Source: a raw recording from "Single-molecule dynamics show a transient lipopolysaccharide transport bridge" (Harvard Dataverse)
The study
One subunit of the machine (LptA, B, C, D or E) is dye-labelled in bacteria, inferred to be live Escherichia coli, and its spots are filmed by TIRF, which lights only the cell side next to the coverslip. These proteins carry LPS from the inner to the outer membrane.

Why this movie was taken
It is one of several recordings of labelled LptC, the inner-membrane-anchored subunit, in cells induced with arabinose (concentration unknown) to make LptC(G153R), a mutant with disrupted LptA binding; uninduced controls exist. Yellow to white: labelled LptC (the file name says "JF-dye"; exact dye and tag unknown). Blue: cell bodies from one inverted phase-contrast still taken about 80 s earlier, repeated in every frame, possibly offset, unable to show change. No stimulus during filming. 150 frames, 0.10 s apart, 0 to 15.2 s, the start of a 51 s recording; a spot-rich 30.7 µm crop, 0.080 µm per pixel, smoothed, background-subtracted, fixed contrast, no bleach or drift correction. Spots may also vanish by bleaching, blinking or leaving the lit zone; some may be dye on the glass. Brightness and spot counts are not comparable between movies.

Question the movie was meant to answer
How do labelled LptC spots behave, moving or staying in place, when LptC(G153R) is induced?

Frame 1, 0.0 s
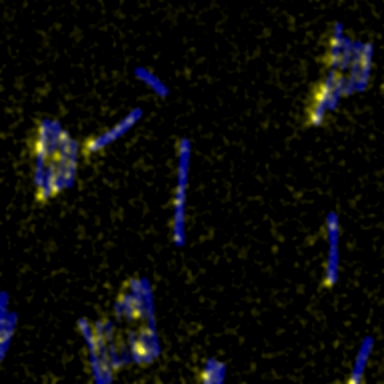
These bacteria, inferred to be live E. coli, build LPS at the inner membrane and must move it across the periplasm to the outer membrane. In the known Lpt machine, LptB2FG uses ATP to pull LPS from the inner membrane. LptC, anchored there by one helix, passes it to LptA, which forms a periplasmic bridge to LptD/E in the outer membrane. A bridged LptC should be tethered, whereas an unbridged one, alone or with LptB2FG, should be freer to diffuse in the inner membrane. Induced LptC(G153R) binds LptA poorly, so the test is whether labelled LptC stays put or wanders; whether the label sits on the mutant itself is not stated.

At the start, labelled LptC is unevenly distributed among the cells. Clustered cells carry several distinct spots over fainter, spread signal, isolated rods show a few spots, often near one end, and one short curved cell shows almost none. The brightest spots may hold several molecules, and the fainter signal could be LptC moving during the exposure or molecules that overlap. Many spots lie just to one side of the rods, so an offset cell image makes polar placement uncertain. One frame cannot separate tethered from diffusing LptC.

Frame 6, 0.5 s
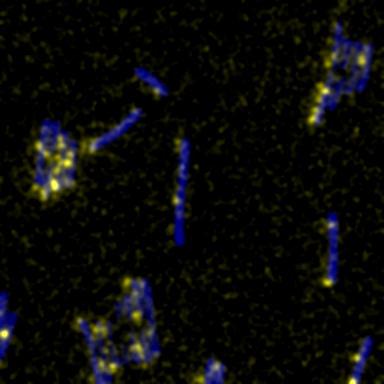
Labelled LptC seems to show two behaviours within half a second. Some spots hold position: one at the end of the isolated rod at right, one near mid-cell on the long rod that stays within about 0.3 µm, and two in the right-hand part of the lower cluster, the brighter of which weakens after 0.3 s. Elsewhere the pattern reshuffles between exposures. On the long rod, signal flashes toward one end at 0.1 to 0.4 s and toward the other at 0.3 s while the mid-cell spot remains, so different molecules are involved, and new bright points appear inside the left cluster.

An inner-membrane protein diffusing at an assumed 0.1 µm²/s would cover about 0.2 µm per frame and 0.45 µm in this interval; a single-helix test protein in this membrane was faster, about 0.4 µm²/s (PMC4276291). The changing signal inside the cluster fits LptC roaming free of a bridge, but blinking or different molecules could look the same, and crowding prevents linking spots there. The persistent spots could be bridged LptC, though half a second is too short to exclude slow or confined diffusion, or dye on the glass. The short curved cell, nearly empty at first, now shows weak signal at one end, so it may contain some LptC.

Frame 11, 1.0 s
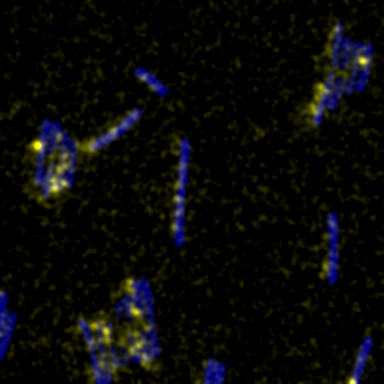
Some labelled LptC is now held in place while much of the rest keeps redistributing. At the left edge of the left cluster, a weak site sharpens at 0.8 s into a bright spot that stays put through 1.0 s. Slowed LptC would concentrate its light this way, so a diffusing molecule may have been captured, perhaps by an LptA bridge, but a dye leaving a dark state or several molecules converging would look similar. It lies just outside the outline, in the direction of the general offset, so dye on glass is also possible. A spot in the upper-right cluster stays within about 0.2 µm for the whole interval, less than the roughly 0.45 µm expected of free diffusion.

Other stationary signal is short-lived: the lower-end spot in the left cluster holds until 0.9 s, then dims, and the far-left cell's spot is gone by 1.0 s. Release, bleaching or blinking could explain these losses. The isolated rod's end spot, earlier called persistent, has also faded.

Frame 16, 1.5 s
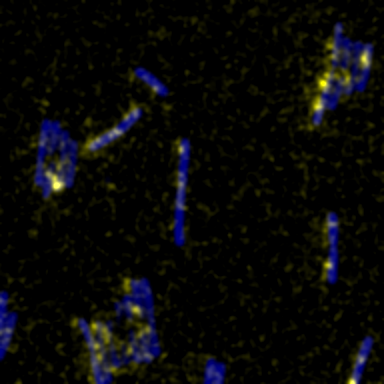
Labelled LptC's immobile states are ending and starting within about a second. The left cluster's edge spot stays fixed and bright through 1.2 s, is a faint smear at 1.3 s and gone by 1.4 s, so it was held for roughly half a second. Such an abrupt loss fits a single dye bleaching or blinking, or LptC released into faster diffusion, and dye on glass could also end this way.

As it fades, signal at the cluster's lower end condenses into a bright spot at 1.3 to 1.4 s, close to where a spot has been since about 0.4 s. This is unlikely to be the same molecule: the sites are over 3 µm apart, against about 0.2 µm per frame for diffusion. LptC already there probably slowed or overlapped.

The upper-right cluster's spot dims at 1.2 s and recovers within about 0.3 µm, so slow or confined motion now spans about a second. On the isolated right-hand rod, a spot brightens at 1.1 to 1.3 s, but about 1.3 µm inward from the end spot that faded, so it is probably another molecule rather than that one blinking back. A second spot at the opposite end stays put.

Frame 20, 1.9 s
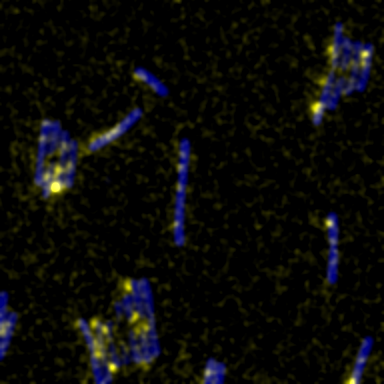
Labelled LptC is again concentrating at a few sites, while the rest keeps redistributing. At the left cluster's lower end, the bright spot smears at 1.6 s, then re-forms within about 0.3 µm and is compact and brightest by 1.9 s. LptC leaving and being recaptured, perhaps by an LptA bridge or a confining patch of membrane, would do this, as would blinking or several molecules overlapping there.

In the lower cluster, one spot at the upper end persists throughout, and another near the lower edge stays put from 1.6 s. In the upper-right cluster, two edge spots sit about 2 µm apart until 1.7 s; one then fades as the other brightens, too far apart for a typical single-frame diffusive step.

On the isolated right-hand rod, three points coexist at 1.6 to 1.7 s, so several molecules are present. The one nearer the originally bright end fades by 2.0 s, while the spot at the opposite end has stayed within about 0.3 µm since about 0.4 s. That is far less than the roughly 0.8 µm a free diffuser would cover, although a cell end also limits movement. Immobile LptC thus persists under induction, though dye on glass remains possible.

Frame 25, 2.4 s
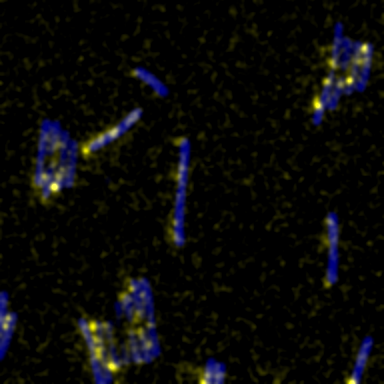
Labelled LptC keeps returning to the same few sites, while other LptC moves. At the left cluster's lower end, the bright spot weakens at 2.1 s as another about 1 µm deeper in the cluster brightens, then is compact again by 2.3 to 2.4 s, within about 0.3 µm of its original place. The lower cluster's lower-edge spot also breaks up at 2.1 s and re-forms at nearly the same point by 2.4 s. LptC release and recapture, perhaps at a surviving LptA bridge, would explain this; blinking, or passing molecules over a fixed one, would look similar.

In the upper-right cluster, one edge spot holds within about 0.3 µm, but the other creeps outward, about 0.8 µm in all since 1.5 s in small steps. That is what a slowly diffusing LptC would do and hard to explain by blinking. The lower cluster's upper-end spot, earlier persistent, disperses from 2.1 s. On the isolated right-hand rod, the long-held end spot stays within about 0.2 µm but weakens at 2.4 s, and weak signal appears at the other end at 2.3 to 2.4 s. Both ends are lit together, so these are different molecules.

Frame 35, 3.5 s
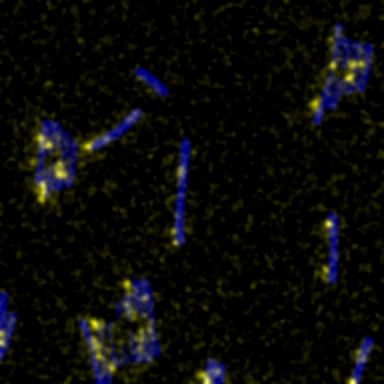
Labelled LptC in the left cluster exchanges one favoured site for others. The lower-end spot weakens and streaks inward by 2.8 s. Bright signal is about 0.4 µm further in at 2.9 to 3.3 s, a shift diffusion could produce, but the next step to 3.5 s is about 0.7 µm. That is long for one typical diffusing LptC, so a second molecule probably lit up where signal appeared at 2.1 s. Two weaker neighbours each hold within about 0.2 to 0.4 µm, one from 2.1 to 3.2 s, the other from 3.0 s. Free diffusion would carry LptC about 0.7 µm in the first of these stays, so it suggests tethering or confinement. On the right-hand rod, the end spot present since about 0.4 s also stays put.

In the tilted rod beside this cluster, signal along the body thins after 2.8 s. The end signal lasts but does not stay still: it lies about 0.8 µm further in by 2.8 s, then back nearer the tip by 3.4 s. A mobile LptC confined by the cell end, or two molecules lighting in turn, would do this. The upper-right cluster's lower edge spot fades around 3.2 s and returns to its place, which fits blinking or recapture.

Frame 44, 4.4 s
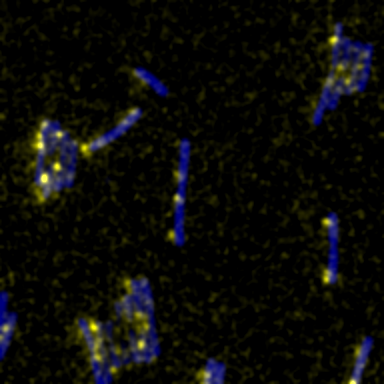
Labelled LptC is held at several sites, next to signal that relocates. On the right-hand rod, an end spot has stayed within about 0.3 µm of one place for some 4 s, when a free diffuser would typically stray over 1 µm. In the lower cluster, the upper-left site has carried a spot in every frame since 2.3 s. The left cluster's inner site, where signal first appeared at 2.1 s, stays within about 0.2 µm from 3.8 to 4.4 s, against about 0.5 µm for free diffusion. A mid-cell spot on the long rod also holds from 3.9 s. The tilted rod's end signal spreads along the body at 3.7 s, then re-forms and stays. Surviving LptA bridges would hold LptC this way despite induction, though membrane confinement, the limit set by a cell end, or dye on glass could too.

At the left cluster's lower end, two spots about 0.9 µm apart resolve at 3.8 s, so more than one molecule occupies this region. The outer fades after 4.1 s; the inner shifts about 0.6 µm further in between 3.9 and 4.3 s in small steps, as a mobile LptC would before slowing there. The upper-right cluster loses its lower edge spot as one over 5 µm away brightens, so these are different molecules.

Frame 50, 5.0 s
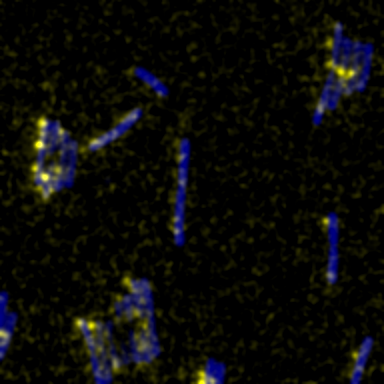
Several held LptC molecules reach the end of their visible stay, while other sites recover their signal in place. The left cluster's inner site stays within about 0.2 µm until 4.7 s, roughly 0.9 s in all, then fades by 5.0 s. The long rod's mid-cell spot holds for about 0.8 s and is lost between 4.7 and 4.8 s. Free diffusion would typically have carried LptC about 0.6 µm in that time, so tethering, confinement or dye on the glass remains likely. Bleaching, blinking or release could end these stays.

The left cluster's lower spot dims at 4.6 s but is bright again by 4.9 s, within about 0.2 µm. An upper-edge spot also dims and returns. Fixed molecules that blink, or sites that recapture LptC, would do this. The tilted rod instead shows movement: its end signal weakens at 4.5 s and a spot about 0.6 µm further in shifts along the body in small steps, reaching about 1 µm from the end site by 5.0 s while dimming. LptC coming loose and diffusing fits this, although a second molecule may have taken over at the first step.

In the upper-right cluster, the top edge signal fades as two inner spots about 1 µm apart emerge, probably different molecules.

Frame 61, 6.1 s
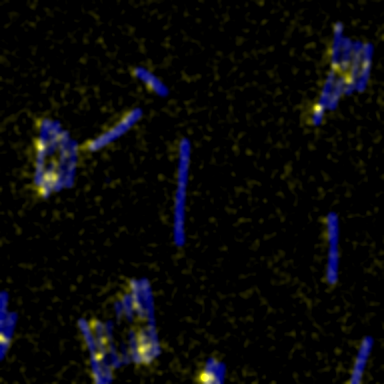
A long LptC stay ends as two isolated rods lose nearly all visible LptC. On the right-hand rod, the end spot present since about 0.4 s, more than 5 s in all and never more than about 0.3 µm from its mean place, fades after 5.6 s; the long rod's two spots go at about the same time. Bleaching, blinking or release would end them. So long a stay at one point fits a bridge or confinement, but several molecules in turn, the cell end itself, or dye on glass could contribute.

On the left cluster's outer edge, where signal has recurred since about 3.9 s, a spot dims from 5.2 to 5.4 s, then returns within about 0.2 µm and stays until 6.1 s. The nearby inner signal is bright again at 5.4 s, about 0.4 µm from its earlier place, and lost by 5.9 s. A lower-end spot appears at 5.5 s and remains within about 0.4 µm. Blinking of tethered LptC or recapture fits the returns; dye on glass remains possible for the outer ones.

The tilted rod's signal is brightest near one end at 5.3 s, at the other end from 5.4 to 5.8 s, then back at the first by 5.9 s, too far for one molecule. Weak mid-cell signal in the short curved cell from 5.4 s strengthens the case that it contains LptC.

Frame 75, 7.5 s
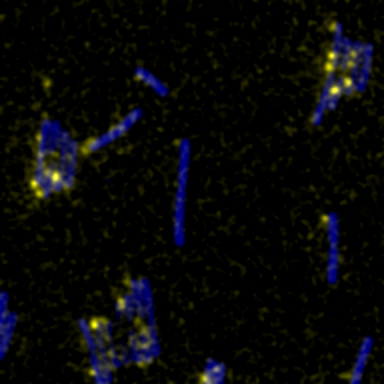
Labelled LptC condenses at the left cluster's lower end, and a control for stationary spots is visible by chance. The inner site there spreads into three coexisting points by 6.8 s, so several molecules are involved, then becomes one compact spot that stays within about 0.2 µm at 7.3 to 7.5 s. Capture, overlap or loss of the neighbours would do this. The outer lower-end spot nearly vanishes at 6.6 s but returns in place, as a blinking tethered LptC or a recapture site would.

The tilted rod's end spot first shifts about 0.5 µm toward the tip, then stays within about 0.3 µm from 6.4 to 7.3 s, against roughly 0.6 µm for free diffusion. In the upper-right cluster, an edge spot and an inner spot also hold from 7.0 s.

A weak fixed spot some 3 µm from any cell is clear again from 6.7 s, in the same place as faint signal at 3 to 4 s. It is probably blinking dye on the glass, so neither immobility nor return in place proves a bridge. The two isolated rods that looked nearly dark had not permanently lost their LptC: the right-hand rod's end flashes at 6.3 and 7.5 s, and the long rod regains weak mid-cell signal.

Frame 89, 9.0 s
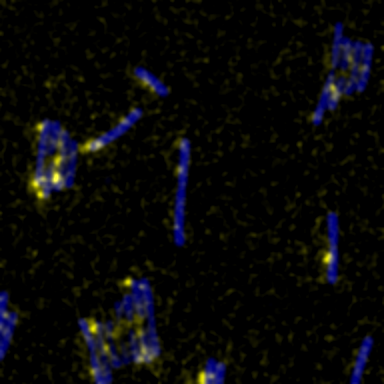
Labelled LptC is held at separate sites, longest in the lower cluster. There the upper-left site has carried a spot in every frame since 2.3 s, within about 0.4 µm, when a free diffuser would typically have gone about 1.6 µm. Its brightness varies, so several molecules may share it. The left cluster's inner spot, first compact at 7.3 s, stays within about 0.3 µm through 9.0 s, against nearly 0.8 µm for free diffusion. About 1.4 µm deeper, a second spot holds within roughly 0.4 µm from 8.1 s. Surviving LptA bridges or confining membrane could hold LptC at such sites. At the outer edge, one spot persists while its neighbour fades by 8.3 s and returns in place by 9.0 s, fitting blinking or recapture. The suspected glass-bound dye outside the cells fades by 7.8 s and is faintly back in place from 8.4 s, as a fixed blinking dye would be.

The tilted rod's end hold weakens as signal spreads along its body at 7.8 to 8.1 s, then re-forms by 8.3 s, joined by a second spot about 1 µm further in. The right-hand rod's end flash is gone by 7.8 s; signal near its middle shifts slightly, then stays put from 8.5 s. The upper-right cluster has lost most bright spots by 9.0 s, through bleaching, blinking or release.

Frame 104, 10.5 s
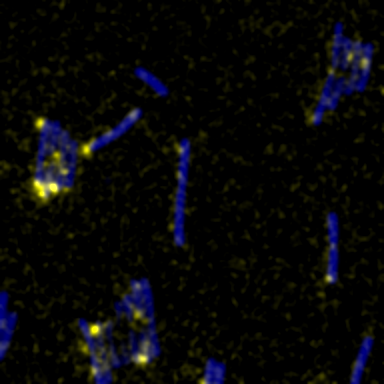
One long LptC hold ends while others continue. In the left cluster, the inner spot held since 7.3 s loses its compact form by 9.5 s. A bright spot at 9.8 s lies about 0.6 µm nearer the lower end, then about 0.9 µm from the original by 10.5 s. This fits released LptC diffusing and slowing again, or a different molecule lighting up. The two outer-edge spots persist.

In the lower cluster, the upper-left site remains occupied within about 0.4 µm, extending its stay to about 8 s, when free diffusion would have covered about 1.8 µm; a second spot about 0.6 µm away from 9.8 s shows that more than one molecule visits. Surviving LptA bridges, membrane confinement or dye on glass could do this. The spot in the cluster's right part flares at 9.2 to 9.5 s and disperses, and the top-edge spot fades by 9.8 s.

On the tilted rod, the end spot dims at 9.2 and 10.2 s and returns, while a separate spot more than 1 µm further in drifts slowly. Seeing both together favours a blinking held molecule beside a mobile one over exchange between them. On the right-hand rod, spots about 2 µm apart are lit together in many frames, so they are different molecules. The upper-right cluster's new inner spots show its losses were not all permanent.

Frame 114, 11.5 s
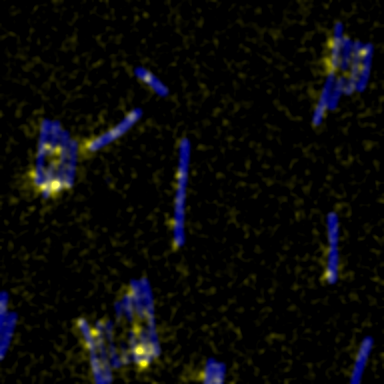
Several held LptC molecules lose their fixed state while one cell group gathers LptC again. In the left cluster, the top-corner spot stays in place through 11.0 s and is gone by 11.2 s. At the lower end, three bright spots break into weaker signal, then one compact spot returns by 11.5 s, within about 0.3 µm of an earlier one. Loss without displacement favours bleaching or blinking of held LptC, and the return fits recapture, overlap or blinking. The lower cluster's long-occupied upper-left site empties at 10.7 s, and a spot about 0.5 µm away, where a second molecule was already visible, takes over.

The tilted rod's end LptC stays within about 0.2 µm until 11.0 s, splits into two spots about 0.5 µm apart at 11.1 s, and then lies progressively further in and weaker, as LptC coming loose would, or as a second molecule would look after the first is lost. In the lower cluster's right part, two spots about 1 µm apart are both present at 10.7 s. The outer is lost by 10.9 s as the inner brightens and stays put until 11.5 s, when the outer place lights up again, so these are different molecules. The short curved cell shows its brightest spot in some time at 11.5 s. Held and mobile LptC still coexist under induction.

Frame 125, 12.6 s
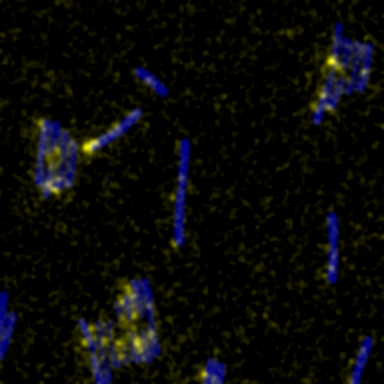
Labelled LptC disperses from two bright sites while gathering at others. At the left cluster's lower end, the compact spot separates by 11.9 s into two about 1.7 µm apart, then three in a row at 12.2 s, and weak spread signal by 12.6 s. Several molecules must share this end, and held LptC coming loose, with bleaching or blinking, would explain the dispersal. The long-lived outer-edge spot stays until 12.1 s and is gone by 12.2 s. In the lower cluster's right part, the outer spot holds about 0.4 s and fades by 12.0 s. A spot flares near the lost inner one at 12.3 to 12.4 s, then blurs among many weak points, as mobile LptC would.

The tilted rod's end LptC is bright again by 12.0 s and remains, its peak wandering about 0.4 µm, a distance that does not by itself separate held from mobile LptC so close to a cell end. The upper-right cluster's left-edge spot stays within about 0.3 µm from 12.2 s, too briefly to establish tethering. The long rod's weak end spot is better evidence: it persists within about 0.2 µm through this interval and has done so since about 10.6 s, roughly 2 s, against nearly 0.9 µm for free diffusion, though dye on glass remains possible.

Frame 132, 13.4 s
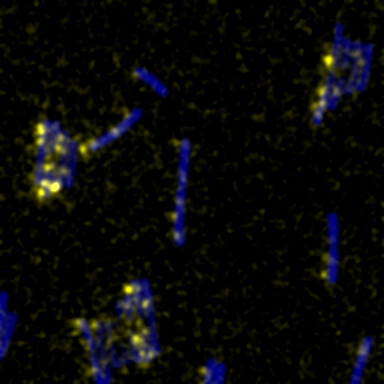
Labelled LptC gathers at several sites in the left cluster within about 0.2 s. Its lower end stays diffuse until about 13.2 s, then forms two bright spots about 1 µm apart by 13.4 s, and signal strengthens along the upper outer edge. Separate molecules must be involved, through capture, overlap or dyes emerging from dark states. Other cells do not brighten comparably, arguing against a field-wide illumination change. The top-corner and outer-edge sites recover near where they faded, so blinking or recapture now seems likelier than permanent bleaching.

The upper-right cluster's left-edge spot, earlier too brief to judge, stays within about 0.3 µm for 1.2 s in all, against nearly 0.7 µm for free diffusion. A bridge, confinement or dye on glass could hold it. The lower cluster's top-edge spot sharpens in place from 12.8 s.

On the tilted rod, two spots about 0.7 µm apart become distinguishable from 12.8 s. The one near the tip lies about 0.4 µm farther out by 13.4 s, a shift free diffusion could produce, while the inner one weakens in place. The long rod's end hold is lost by 12.9 s.

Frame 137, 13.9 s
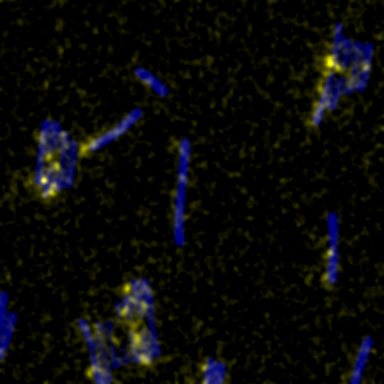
The gathering of LptC at the left group's lower end comes apart in steps, its spots fading separately. The brightest spot stays within about 0.2 µm through 13.7 s and is lost by 13.8 s, leaving a weaker neighbour about 0.9 µm away nearly in place. Abrupt loss beside a surviving spot fits bleaching or blinking of one or a few dyes, or release into fast diffusion. On the upper outer edge, the top spot fades by 13.6 s, while the one below it sharpens until 13.8 s, then vanishes within a frame.

On the tilted rod, two spots about 0.8 µm apart are clearly resolved at 13.6 s, when the inner one flares. It then dims but remains at the same place within about 0.2 µm, and the outer spot also stays. The rod's end therefore holds at least two LptC molecules, and some earlier smearing there probably reflected their changing brightness rather than one molecule coming loose.

The upper-right cluster's left-edge LptC persists, extending its hold to about 1.7 s, though dye on glass remains possible.

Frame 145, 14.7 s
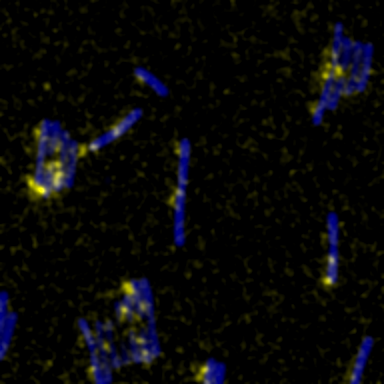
Labelled LptC regathers at the left cluster's lower end, so this remains a recurrent site shared by several molecules. Its signal weakens at 14.2 s, then one spot holds within about 0.4 µm from 14.3 to 14.6 s. A second, roughly 1.2 µm away at the corner, brightens nearly in place from 14.4 s as the first dims. That separation argues against one diffusing LptC; capture, overlap or dark-state recovery would explain the exchange.

On the tilted rod, the outermost spot stays within about 0.2 µm for 0.8 s, dimming and returning, against nearly 0.6 µm for free diffusion. A second LptC spot about 1.1 µm inward is just as steady, so two held molecules are likelier than one held and one mobile, though the outer could be dye on glass. On the right-hand rod, by contrast, a spot has crept about 0.8 µm toward the end since 13.0 s in small steps, as slowly diffusing LptC would.

The upper-right cluster's left-edge hold breaks up: by 14.7 s two weaker spots flank a point about 0.8 µm from it, fitting release or different molecules. The lower cluster's top-edge spot dims but stays within about 0.2 µm throughout, as a held molecule would.

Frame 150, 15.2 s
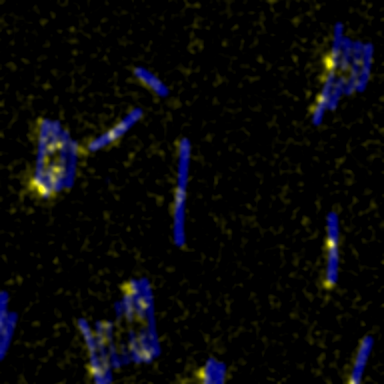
Both behaviours of labelled LptC persist to the end of the movie. At the left cluster's lower corner, the brightest signal stays within about 0.2 µm in most frames, about 0.8 s since it appeared at 14.4 s, against nearly 0.6 µm for free diffusion. It splits into two spots about 0.8 µm apart at 15.1 s, so more than one molecule shares this retention site, while signal just inside the cluster keeps reshuffling. The lower cluster's top-edge spot stays within about 0.2 µm, as it has for about 2.4 s, when a free diffuser would have gone about 1 µm.

The tilted rod's outer spot fades by 15.1 s, through bleaching, blinking or release, while LptC at mid-body holds within about 0.2 µm. On the right-hand rod, LptC lights up near the middle at 14.9 s as the end signal fades, but both are present by 15.2 s, about 3 µm apart: different molecules. In the upper-right cluster, two edge spots give way to one.

Induction therefore leaves some LptC immobile here, perhaps on surviving LptA bridges, but confinement or dye on glass remains possible. Whether the mobile share rose needs tracked molecules and the uninduced control.

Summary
In the known Lpt machine, LptB2FG uses ATP to extract LPS from the inner membrane, and LptC passes it to an LptA bridge leading to LptD/E in the outer membrane. A bridged LptC should be tethered, while an unbridged one should diffuse more freely; another inner-membrane protein, TolA, loses mobility when linked to the outer membrane (PMC5852019). Here labelled LptC did both throughout. The longest-occupied sites were the lower cluster's upper-left site, filled in every frame from 2.3 to 10.6 s within about 0.4 µm, and one end of the right-hand rod, from about 0.4 to 5.6 s within about 0.3 µm. Shorter holds included the left cluster's inner site at 7.3 to 9.0 s, the long rod's end at 10.6 to 12.8 s, and the lower cluster's top edge from 12.8 s to the end. Other spots visibly moved: an upper-right edge spot crept about 1 µm between 1.0 and 2.2 s, and a right-hand rod spot about 0.9 µm from 13.0 to 14.8 s. Holds ended by bleaching, blinking or release, which the frames cannot separate, and several sites lit up again in place. Total signal varied and ended somewhat lower, but neither behaviour showed a clear trend.

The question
Partly answered. With LptC(G153R) induced, some labelled LptC sites stay in place for about 0.5 to 8 s, though one molecule need not fill a site throughout. Other LptC moves. On the isolated rods, where spots can be linked, mean-squared displacement along the cell grew from 0.016 µm² at 0.1 s to 0.12 µm² at 1 s and 0.20 µm² at 1.5 s, roughly 0.06 µm²/s. Linking favours slow spots, so faster LptC is probably missed; a single-helix test protein moved at about 0.4 µm²/s (PMC4276291). Immobility does not prove an LptA bridge: a fixed spot 3 µm from any cell blinks on and off in place through the movie. Such spots are few, about three clear ones in some 740 µm² of cell-free glass, so dye on glass is unlikely to explain most holds; confinement and cell ends could. Whether induction increased the mobile share remains open. A simple linking comparison of four induced and two uninduced recordings gave overlapping displacements (mean-squared about 0.10 to 0.19 and 0.08 to 0.15 µm² at 1 s), with both held and moving spots in each group.

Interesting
1. LptC repeatedly occupies a few sites: the left cluster's lower end (2.4, 6.1, 15.2 s), often as several spots together, and the lower cluster's upper-left site for about 8 s. These could be lasting retention sites, perhaps several bridges or confining membrane patches. Fairly sure of the recurrence, unsure of the cause. Test: map localizations over the full 51 s, with co-labelled LptD and fixed-cell blinking controls.

2. The tilted rod's LptC favours one end (0.0, 2.4, 12.6 s). Much of what looks like one spot smearing and re-forming may be two or more molecules changing brightness, since spots about 1 µm apart coexist there from 8.2 to 10.4 s and from 12.8 to 14.7 s; at 4.5 to 5.0 s one instead shifts along the body. Moderately sure of the two spots, unsure whether LptC exchanges between held and mobile states. The cell image is offset by about 0.4 µm. Test: sparser labelling, registered cell outlines and diffusion-state analysis of tracks.

3. Cells differ in visible LptC: clusters stay spot-rich, while the short curved cell shows little and the long rod is nearly dark at 6.1 s. Expression, labelling or contact with the lit zone could differ. Fairly sure of the difference, not its cause. Test: measure whole-cell label and mutant level, then compare mobility cell by cell.

